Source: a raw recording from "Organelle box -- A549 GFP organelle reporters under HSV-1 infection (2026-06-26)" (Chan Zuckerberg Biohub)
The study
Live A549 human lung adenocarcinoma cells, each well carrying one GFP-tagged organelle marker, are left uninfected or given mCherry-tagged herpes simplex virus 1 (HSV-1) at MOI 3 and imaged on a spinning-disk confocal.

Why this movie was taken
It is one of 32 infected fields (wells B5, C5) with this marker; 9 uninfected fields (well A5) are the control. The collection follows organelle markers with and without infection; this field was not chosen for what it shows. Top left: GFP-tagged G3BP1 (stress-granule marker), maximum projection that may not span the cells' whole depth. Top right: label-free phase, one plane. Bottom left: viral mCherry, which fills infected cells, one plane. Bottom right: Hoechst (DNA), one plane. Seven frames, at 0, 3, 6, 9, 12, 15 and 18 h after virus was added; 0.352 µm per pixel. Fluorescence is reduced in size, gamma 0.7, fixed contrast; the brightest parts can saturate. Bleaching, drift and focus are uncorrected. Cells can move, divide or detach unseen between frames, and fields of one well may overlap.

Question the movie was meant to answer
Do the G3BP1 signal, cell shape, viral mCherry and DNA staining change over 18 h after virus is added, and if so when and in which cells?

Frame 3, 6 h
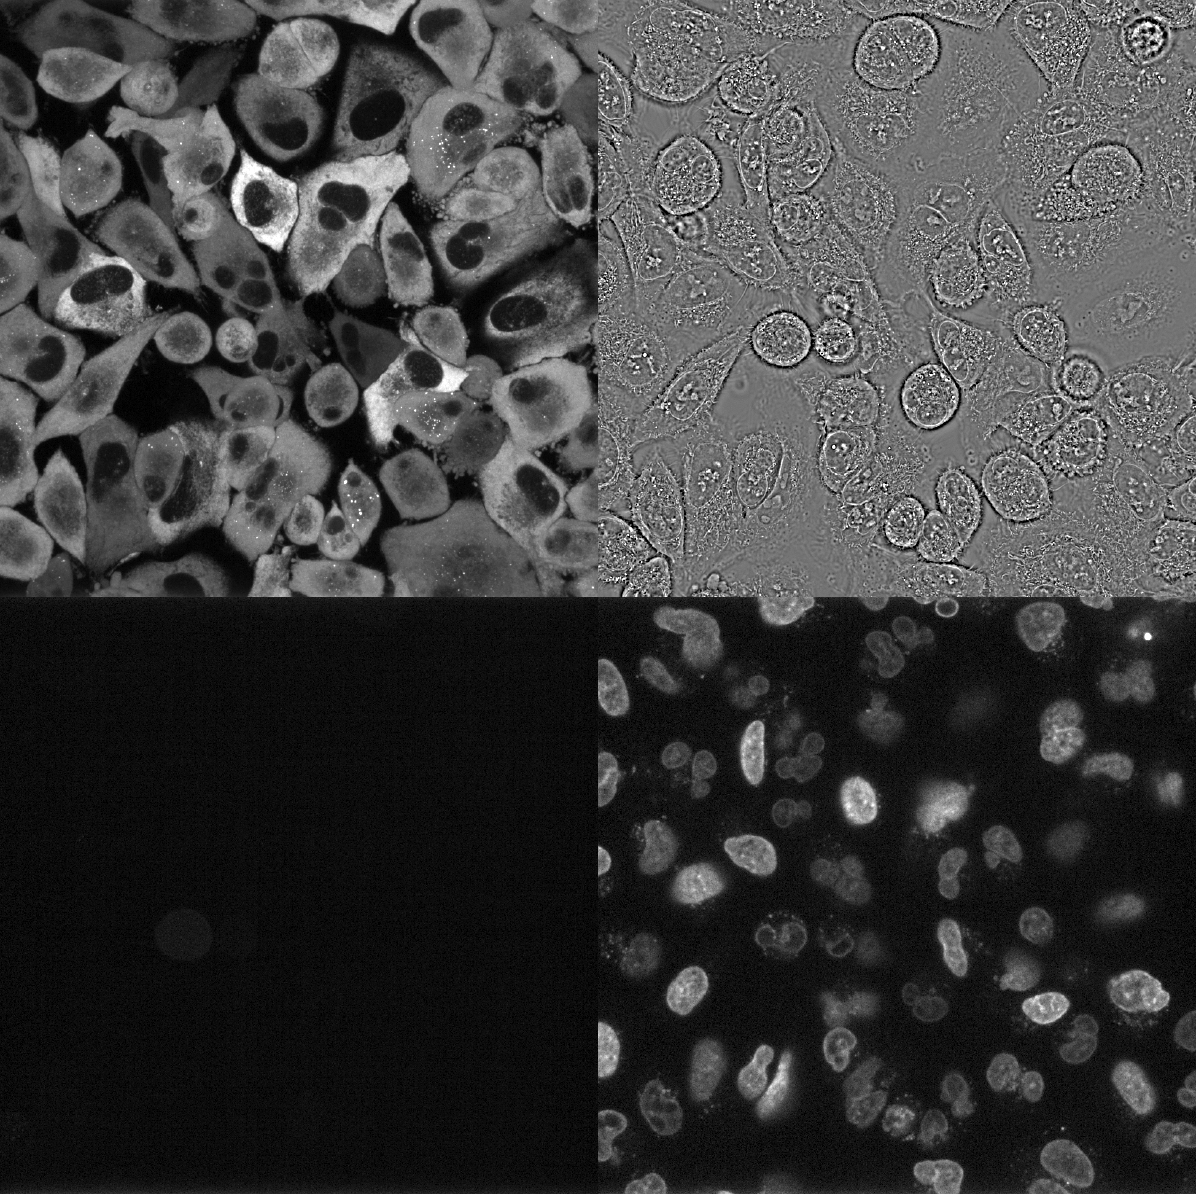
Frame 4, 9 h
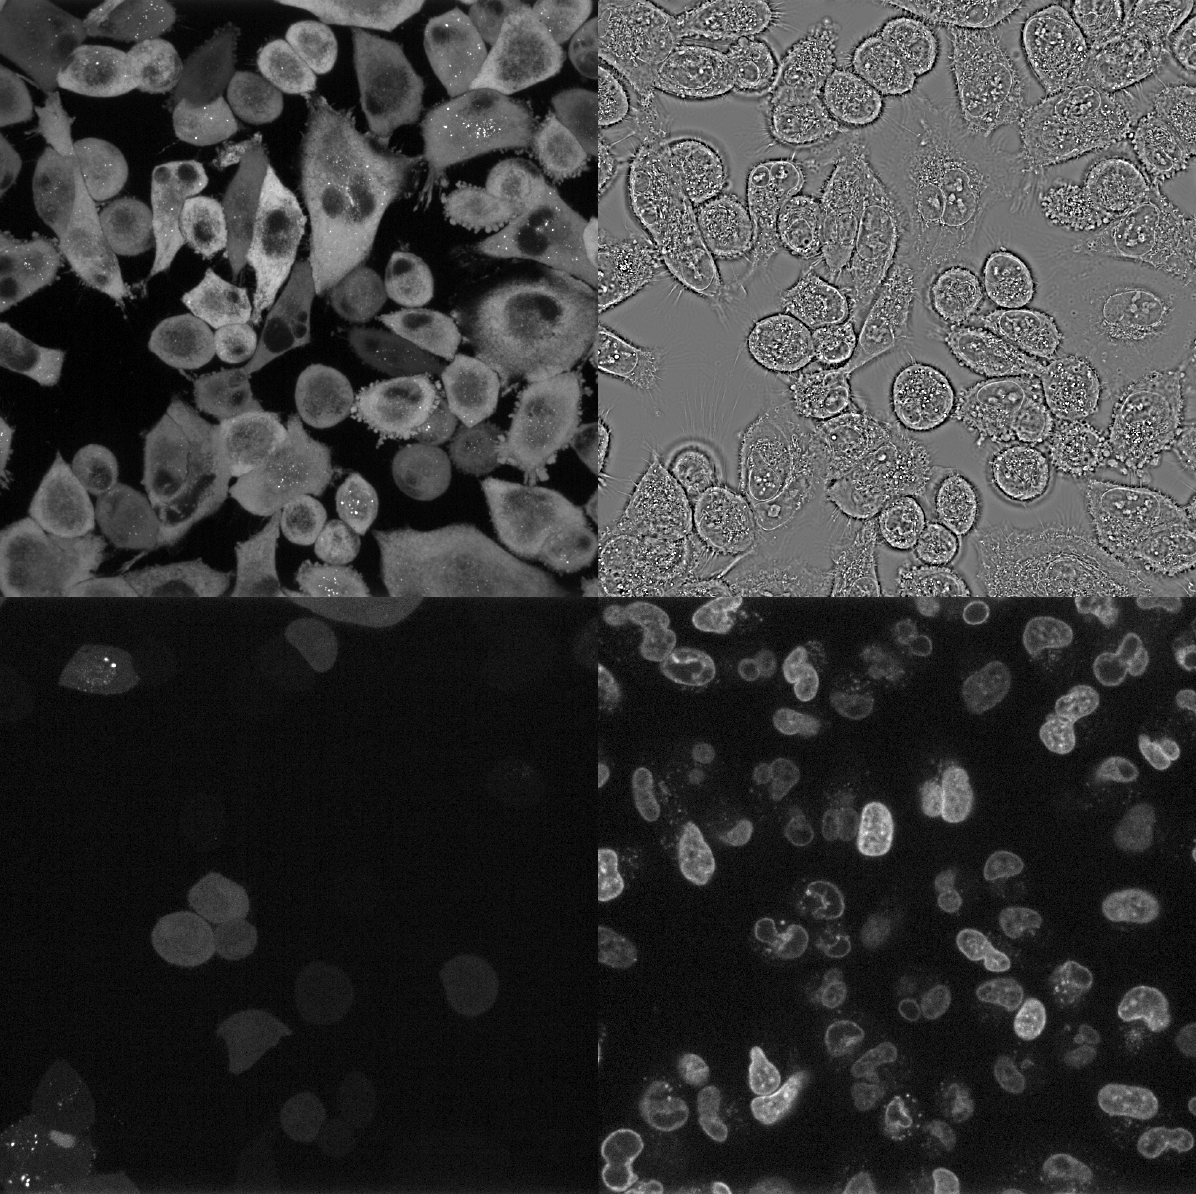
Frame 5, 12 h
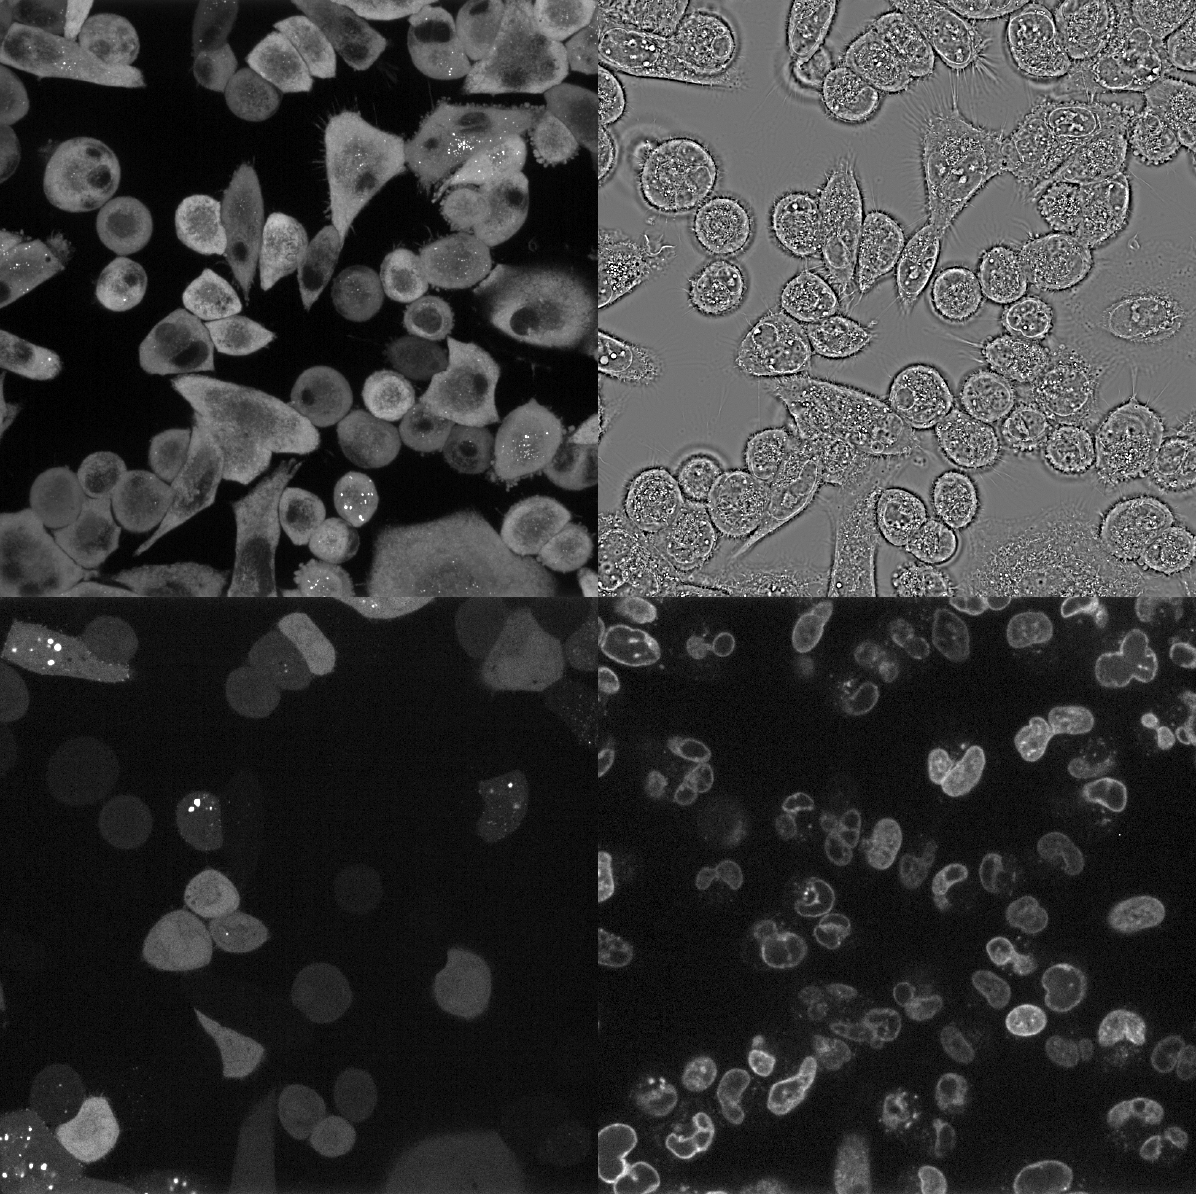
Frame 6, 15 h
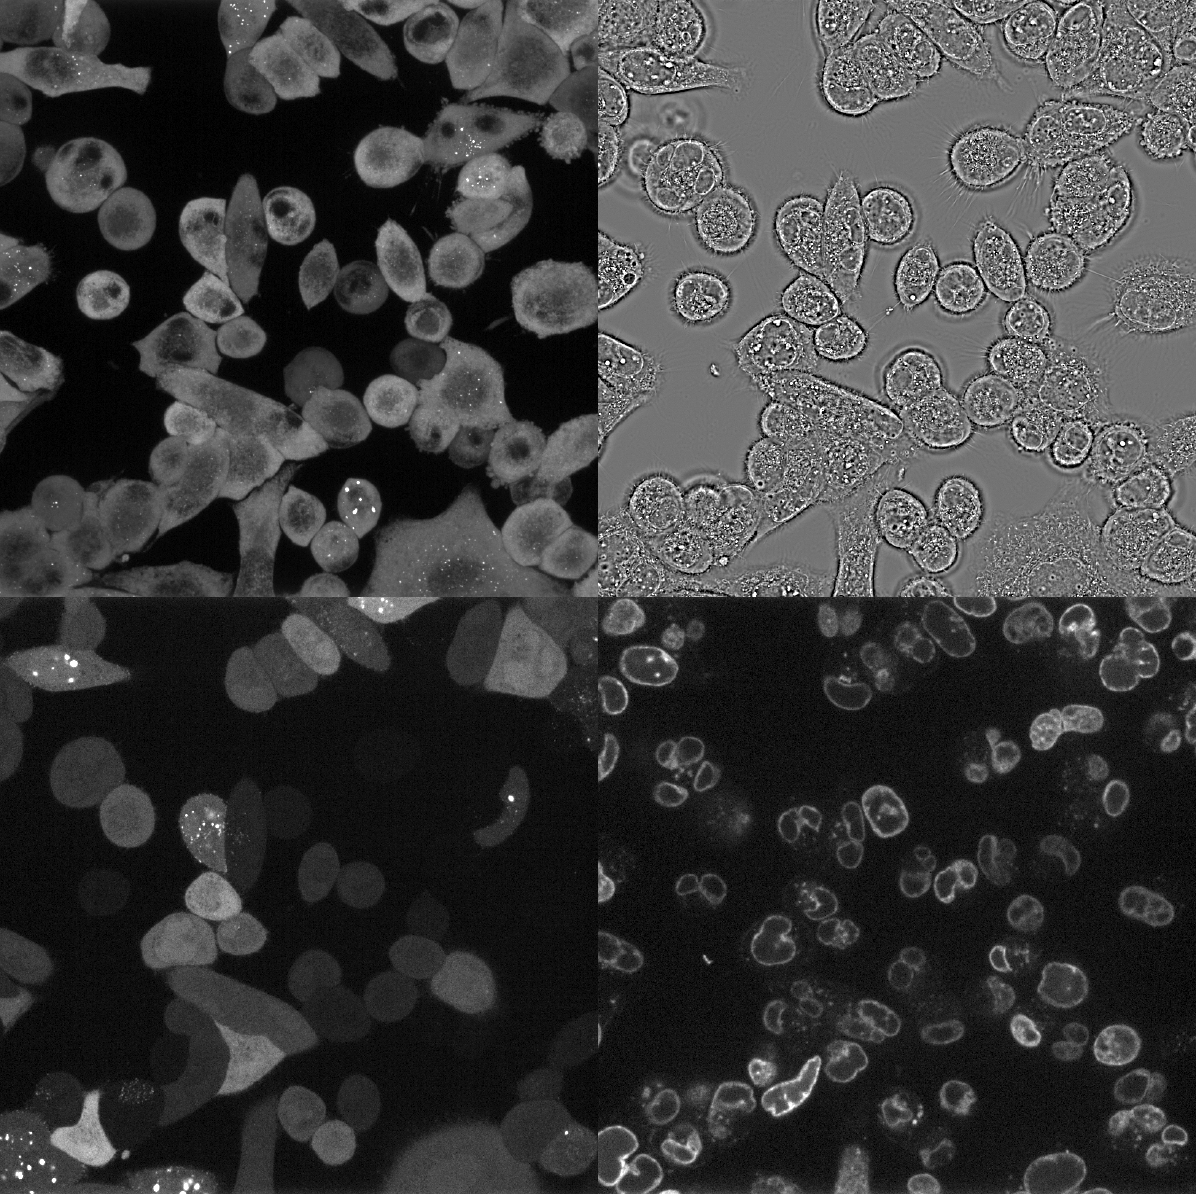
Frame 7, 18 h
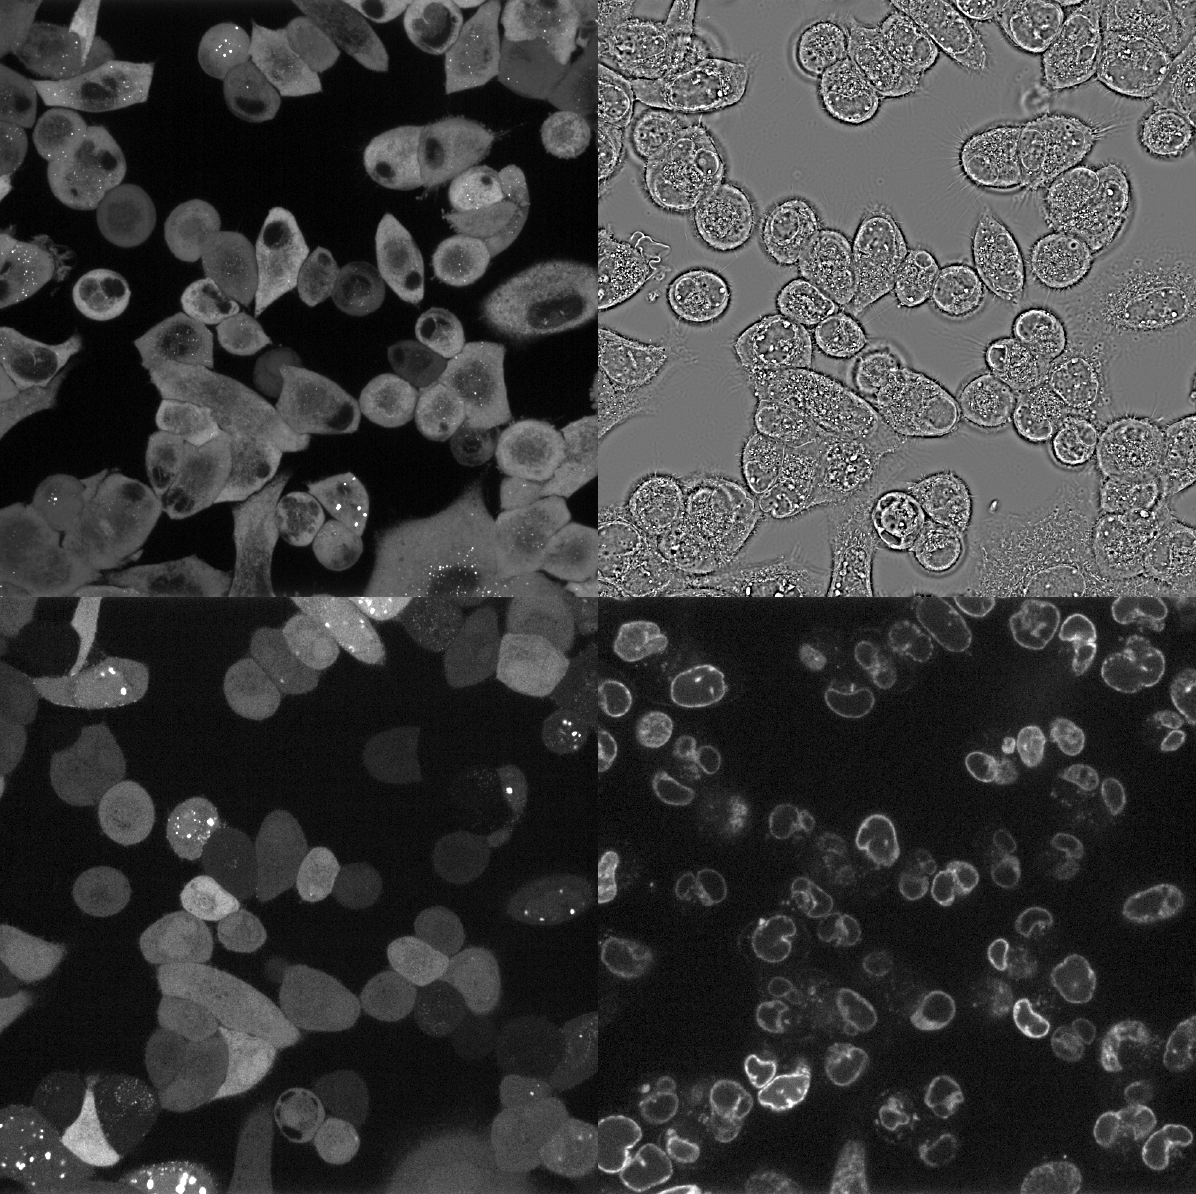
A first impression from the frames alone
One infected cell keeps G3BP1 condensates for at least 12 h while they coarsen and its mCherry stays low. Seen: about ten foci at 6 h become fewer, larger ones by 15-18 h, while mCherry appears faintly at 9 h, rises, and stays dimmer than in neighbours. Known: wild-type HSV-1 usually prevents stress-granule accumulation. Inference: this may be a cell where viral restraint of granules failed, and stalled translation could be slowing viral expression. The persistence and coarsening resemble ageing condensates or G3BP1 aggregates more than a transient stress response. It is one cell sampled every 3 h, so fusion and ripening cannot be separated from loss and re-formation.

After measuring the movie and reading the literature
Growing G3BP1 clumps in one stalled infected cell
In one of 115 tracked cells in herpes-infected wells, clumps of a stress-granule protein were present in every frame from 6 to 18 hours and grew after 9 hours while the virus's red signal stopped rising after 12 hours, but other cells stalled with few or no detected clumps, so a link is not shown.

G3BP1 nucleates stress granules, which form when translation stalls. Wild-type HSV-1 is generally reported not to let them accumulate (PMC4810271). The first reader picked one infected A549 cell with G3BP1 foci from 6 to 18 h. What the foci contain, whether translation stopped, and whether either slowed the virus cannot be tested in these movies.

Seen: the cell has foci in 5 of 5 frames. Coarsening is not steady. Foci shrink from 6 to 9 h, then grow; with either threshold the detected share of cell GFP rises 3- to 4-fold from 9 to 15 h (2.5 to 10.3%, or 3.3 to 10.7%). With the looser threshold, total focal area at 18 h is no larger than at 6 h. The maximum projection may miss depth and overlay foci, so the dip and some growth could be optical; the foci themselves are very unlikely to be. mCherry appears by 9 h, doubles by 12 h and stops (58, 63, 62), while two touching neighbours reach 201 and 242.

How general is it? This course was found in 1 of 115 tracks in four infected fields. Four tracks have repeated foci; their final mCherry is 51, 34, 4 and 225. Nine tracks with foci at 9 h ended dimmer (p=0.001), but six of them became positive only at 15 h and one never did. After matching onset the link is suggestive at best (one-sided p=0.074), tracks from 6 h show none (p=0.63), and the 18/12 h ratio does not depend on foci (p=0.87). About 12 of 46 early starters plateau as strongly as this cell, and 18 with at most one detected focus have ratios <=1.25. Foci are therefore not shown to be needed for a stall.

The control evidence is by eye: two uninfected fields show only small puncta. The automatic count does not separate infected from control (5.6% vs 5.3% of cell-frames, pooled); the viewed control hits were nuclear texture, edges or small puncta, and their focal share was at most 1.3% against 7.5-9.3% in the target, a cut-off seen after the fact.

One cell in field_B_5_9 kept foci for 9 h with almost no mCherry; one in field_C_5_10 nearly lost and regained them, so 3 h sampling can make cycling look like persistence.

Nearest known: PMC13431489, replication-dependent GFP-G3BP1 granules in HSV-1-infected HT1080 cells with low translation. What is left is a single A549 cell followed with its viral reporter: an anecdote that fits known biology, with a protein aggregate in a failing cell not excluded.

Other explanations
1. A common state (late, weak or abortive infection, sick cell, sensing) yields foci and low viral output without a causal link between them: about 55% for the foci-mCherry relation. For: of the 4 early starters ending at or below 60 units, maximum detected foci were 8, 1, 0 and 0. The cell with 1 (main 52,506: 23/41/44/41) was flat from 12 h, before visible foci at 15 h. Field_C_5_12 (585,426), no detected foci, 25/56/72/69. Most plateau tracks were not checked by eye and a few look mis-tracked. Against: the uncorrected 9 h association.
2. Non-translational G3BP1-GFP aggregate, or failing cell: about 30% for what the foci are. For: few, bright, growing bodies. Against: cell intact, no phase-dense bodies at foci. Not excluded.
3. Loss and re-formation between frames: about 35%. For: 9 h dip; field_C_5_10 cell with foci at 6-12 h, almost none at 15 h, many at 18 h. Against: foci in every frame here.
4. Fusion or ripening, including of foci below detection: about 35%; cannot be separated from new recruitment, since detected share rises but invisible small foci could supply it.
5. Imaging artefact. The foci themselves: under 5% (present in 5 frames, not in mCherry or Hoechst). The 9 h dip and part of the growth: about 20%, since the maximum projection may omit depth and overlays foci, and size reduction blurs small ones. mCherry halt from single-plane focus: about 10%; touching neighbours keep rising.

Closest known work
Nearest: PMC13431489 (opened): HT1080 stably expressing GFP-G3BP1, HSV-1 at MOI 1; granules need virus replication, % of cells with granules rises at 24 and 36 h, coincide with reduced OPP; STING/PERK dependent. Same: G3BP1 granules in a subset of HSV-1-infected cells. Differs: other cell line, later times; no single-cell tracking of focus size with a viral reporter in the passages read. Left as new: one A549 cell's 6-18 h focus course beside its viral reporter.
PMC12839087 (opened, passages): real-time GFP-G3BP1 in HT1080 after DNA ligands; granules assemble then decline. No HSV-1 tracking in the passages read.
PMC4810271 (opened, passages): review; granules are not observed to accumulate after HSV-1 strains F and KOS or HSV-2 strains HG52, G and 186.
PMC6513825 (opened, passages): review; vhs-defective HSV-1 induces PKR-dependent granules.
PMC11083458 (opened, passages): states vhs-knockout viruses induce granules; some vhs homologues induce G3BP1 granules when expressed.
PMC10317221 (opened): no mention of stress granules or G3BP.
PMC6570482, PMC6814756, PMC10374626 (not opened, abstracts): HSV-1 single-cell heterogeneity.
PMC12978184 (not opened, abstract): A549 G3BP1-GFP knock-in, chemical stress; no virus.

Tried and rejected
A looser focus detector counted nuclear texture and edges, so a stricter one was used; it still does not separate infected from control by count, so its group statistics are weak evidence. It counts 4/8/6/4 foci in the target at 9-18 h, against 5/10/7/6 by hand-placed ellipses. Automatic segmentation split the target at 15 h. Tracks are position-only (115 of 317 cells at 9 h). The four persistent-focus tracks end at mCherry 51, 34, 4 and 225. A fixed-threshold repeat of the growth curve and a by-eye check of all focus-positive tracks were not run. Granule content, reversibility, fusion and translation cannot be tested here.

